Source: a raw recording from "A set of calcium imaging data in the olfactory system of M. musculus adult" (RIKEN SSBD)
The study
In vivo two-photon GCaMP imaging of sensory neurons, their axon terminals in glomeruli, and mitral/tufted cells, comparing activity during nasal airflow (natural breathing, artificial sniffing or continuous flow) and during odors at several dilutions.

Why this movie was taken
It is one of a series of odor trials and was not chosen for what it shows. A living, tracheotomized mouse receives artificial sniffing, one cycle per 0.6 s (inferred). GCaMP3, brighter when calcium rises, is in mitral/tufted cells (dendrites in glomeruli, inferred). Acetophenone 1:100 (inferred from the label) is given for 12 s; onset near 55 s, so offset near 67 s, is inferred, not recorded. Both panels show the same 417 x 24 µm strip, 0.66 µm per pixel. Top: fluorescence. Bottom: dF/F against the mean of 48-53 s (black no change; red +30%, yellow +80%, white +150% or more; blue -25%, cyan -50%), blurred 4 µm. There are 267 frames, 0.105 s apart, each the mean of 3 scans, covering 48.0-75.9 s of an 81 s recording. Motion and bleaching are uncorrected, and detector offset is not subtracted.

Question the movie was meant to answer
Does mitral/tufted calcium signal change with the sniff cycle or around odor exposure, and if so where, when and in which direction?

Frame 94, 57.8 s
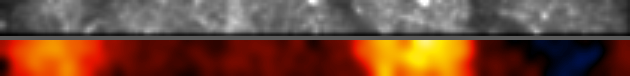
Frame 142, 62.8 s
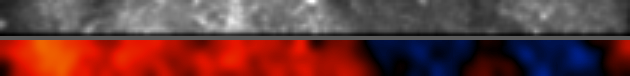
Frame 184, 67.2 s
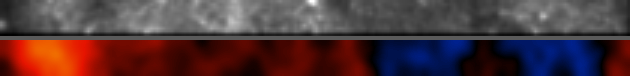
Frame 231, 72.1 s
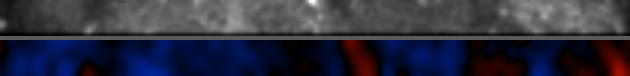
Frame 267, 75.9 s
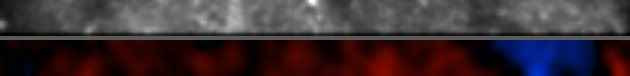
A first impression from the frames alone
The glomerulus that fell silent during odor becomes active in sniff-paced steps, above its resting level, about 7-8 s after odor offset. Seen: after a shallow low (about 9% under its mean near 67.5-68 s), this stretch returns to its mean by about 73.8 s. It then peaks near 6% at 74.4 s, 9% at 75.0 s and 16% at 75.6 s, while the outermost patch stays at or below its mean. The 75.1 s sheet frame shows it raised while the broad stretch is low. Its pre-odor sniff rhythm was very weak. According to the summary, a late rise recurs in the other trials. Inference: recovery from receptor adaptation or fading inhibition may overshoot, so that ordinary airflow drives tufts it hardly drove before. Residual odor re-entering the nose could do the same. The movie ends while the signal is still raised, so its full size and duration are unknown.

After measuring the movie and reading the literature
Odor-silenced glomerulus becomes active after odor ends
In four of four trials of one imaging field, a patch of smell-processing dendrites that answered an odor first and then fell silent while the odor was still on rose above its resting level about seven seconds after the odor ended, pulsing with each artificial sniff but at a different point of the sniff cycle from its original response; the cause is untested.

What could not be tested comes first: there are no blank trials, no odor or airflow record, no sensory-terminal images and no other odor or dose. The cause is therefore inferred. What is seen comes from one glomerulus in one field, in 4 of 4 trials.

This glomerulus reaches half of its odor peak before the other measured regions in 4/4 trials, by one or two frames. It loses its response while acetophenone is still on, dropping below resting brightness by about 61-62 s. After offset near 67.5 s it recovers slowly and overshoots. In the main movie it is 12% under its mean at 67.5-69 s and 9.5% above at 74.5-76 s; the other trials reach +15.6, +5.4 and +16.0%. Peaks fall near 74.4, 75.0 and 75.6 s, one per sniff; in trial 19 the first is still below baseline. Late sniff amplitude is 2.4-5.7%, against at most 1.7% before odor. Other regions of the same width change by at most 4.9 points, this one by 14-24.

A further result was not in the first reading. Against the broad stretch as a sniff clock, odor-driven pulses lead by 93-110 degrees and late pulses lag by 110-122 degrees, in 4/4 trials. The glomerulus returns at a different point of the sniff. Whether that is later or earlier cannot be told within a repeating cycle, and each estimate uses fewer than four cycles.

Processing is unlikely to have made this. Three-scan averaging still samples each 0.6 s cycle about 5.7 times and is the same for all regions; the gray panel does not depend on the dF/F baseline or heavy blur; shifting the region by a pixel changes the signal by at most 0.09%. Cutting the recording at 75.9 s hides the peak and end of the event. Axial motion was not measured.

I favor recovery of a sensitive, silenced input answering residual odor (about 45%), over release from inhibition (about 35%). Against my choice, the shrinking odor response did not become later in the sniff, and the left glomerulus shows no residual odor. Trial 19 is weak, and the outermost patch also rises in two trials.

The nearest paper opened describes OFF and rebound responses in juxtaglomerular cells (PMC3578271). The seven-second delay and changed sniff phase were not in the passages I read, but the probable source, the afterimage paper and Lecoq 2009 could not be opened. This is a reproducible new case of a known kind.

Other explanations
1. Circuit release, about 35%: inhibition built up during odor fades and overshoots, letting airflow-driven input through. For: below baseline from about 62 to 73 s; a new sniff phase; rebound above prestimulus firing exists in odor-inhibited juxtaglomerular cells. Against: that recovery is rapid, here it takes about 7 s; almost no airflow rhythm before odor.
2. Non-monotonic concentration response, about 10%: sensitive glomeruli can be suppressed at high concentration, so falling residual odor could re-excite this one. Against: the first response was strong, so time-dependent adaptation is still needed.
3. Unrecorded second stimulus, valve event or late odor wave near 74 s, about 7%. For: similar timing in 4/4; the patch also rises in 18 and 19. Against: other same-width regions change by at most 4.9 points; slow recovery begins at about 69 s.
4. Motion, focus, bleaching or display processing, under 3%. Lateral shifts are at most 0.7 px and moving the region by 1 px changes its signal by at most 0.09%. Against this dismissal: the in-target vertical motion estimate at sniff frequency rose in trial 17 (0.09 to 0.33 px) and trial 20 (0.04 to 0.16 px) but fell in 18 and 19; axial motion was not measured.
5. Chance spontaneous burst, under 1%: 4/4 at matched time and sniff phase.

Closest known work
Nearest opened: PMC3578271. Juxtaglomerular cells and about 2% of responding glomerular regions show OFF responses; some odor-inhibited cells rebound above prestimulus firing. Same: excitation after odor. Differs: juxtaglomerular rather than mitral/tufted, and rapid. Left as new, within what I read: the roughly 7 s delay in a glomerulus that was first strongly excited and then silenced, and the changed sniff phase.

PMC11908152 (opened): sensitive mitral/tufted glomeruli can be non-monotonic with concentration. Differs: concentration series; no delayed post-odor recovery in passages read.
PMC4585128 (opened): 30 s odor habituates mitral/tufted glomeruli for minutes, peripherally. Differs: reduced responses, no rise above baseline in passages read.
PMC7198493 (opened): sensory neurons lacking OMP are silenced by depolarization and recover seconds later. Differs: knockout, single neurons, return only to basal.
PMC8369031 (opened): adaptation review; cites Lecoq 2009 (PMC6666444, could not be opened) as an exception to tonic, monotonic terminal responses.
PMC8059884 (opened): glutamate onto mitral/tufted dendrites can outlast odor; no delayed return in passages read.
PMC3610170 (opened): apparent offset responses in awake mice from sniff bursts; here sniffing is artificial and regular.
PMC8127944 (opened): uses a 1 s post-plume window because of tufted-cell rebound; differs in delay.
PMC8474650 (opened) and PMC3027679 (opened): no match on the words searched.
PMC3761593 (odor afterimage; not openable): not read, so a precedent there cannot be excluded.

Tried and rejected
Motion (regional registration; per-frame motion and region-shift test): cannot give the size of the rise. Global brightness: other regions do not follow. Correlation of the late-rise map with the odor map (0.76-0.82): not diagnostic, since correlation with baseline brightness is 0.75-0.81. Trial-clock rather than sniff locking: target phase varies between trials with the broad rhythm while the lag stays constant. Unequal onset thresholds in checks could have favored this stretch; redone with equal criteria in a check. The first registration script failed and was rerun. The patch's late rise as part of the same event: only 2 of 4 trials, and it resembles its pre-odor bursts. My earlier wording 'nearly opposite phase' is narrowed to 'different': the separation is about 145-155 deg, modulo a cycle.

Measurements against the reading: trial 19 is weak (interior mean +4.8%, below its single-frame pre-odor maximum of 5.5%), and in trial 17 the interior mean only equals its pre-odor single-frame maximum of 8.5%.

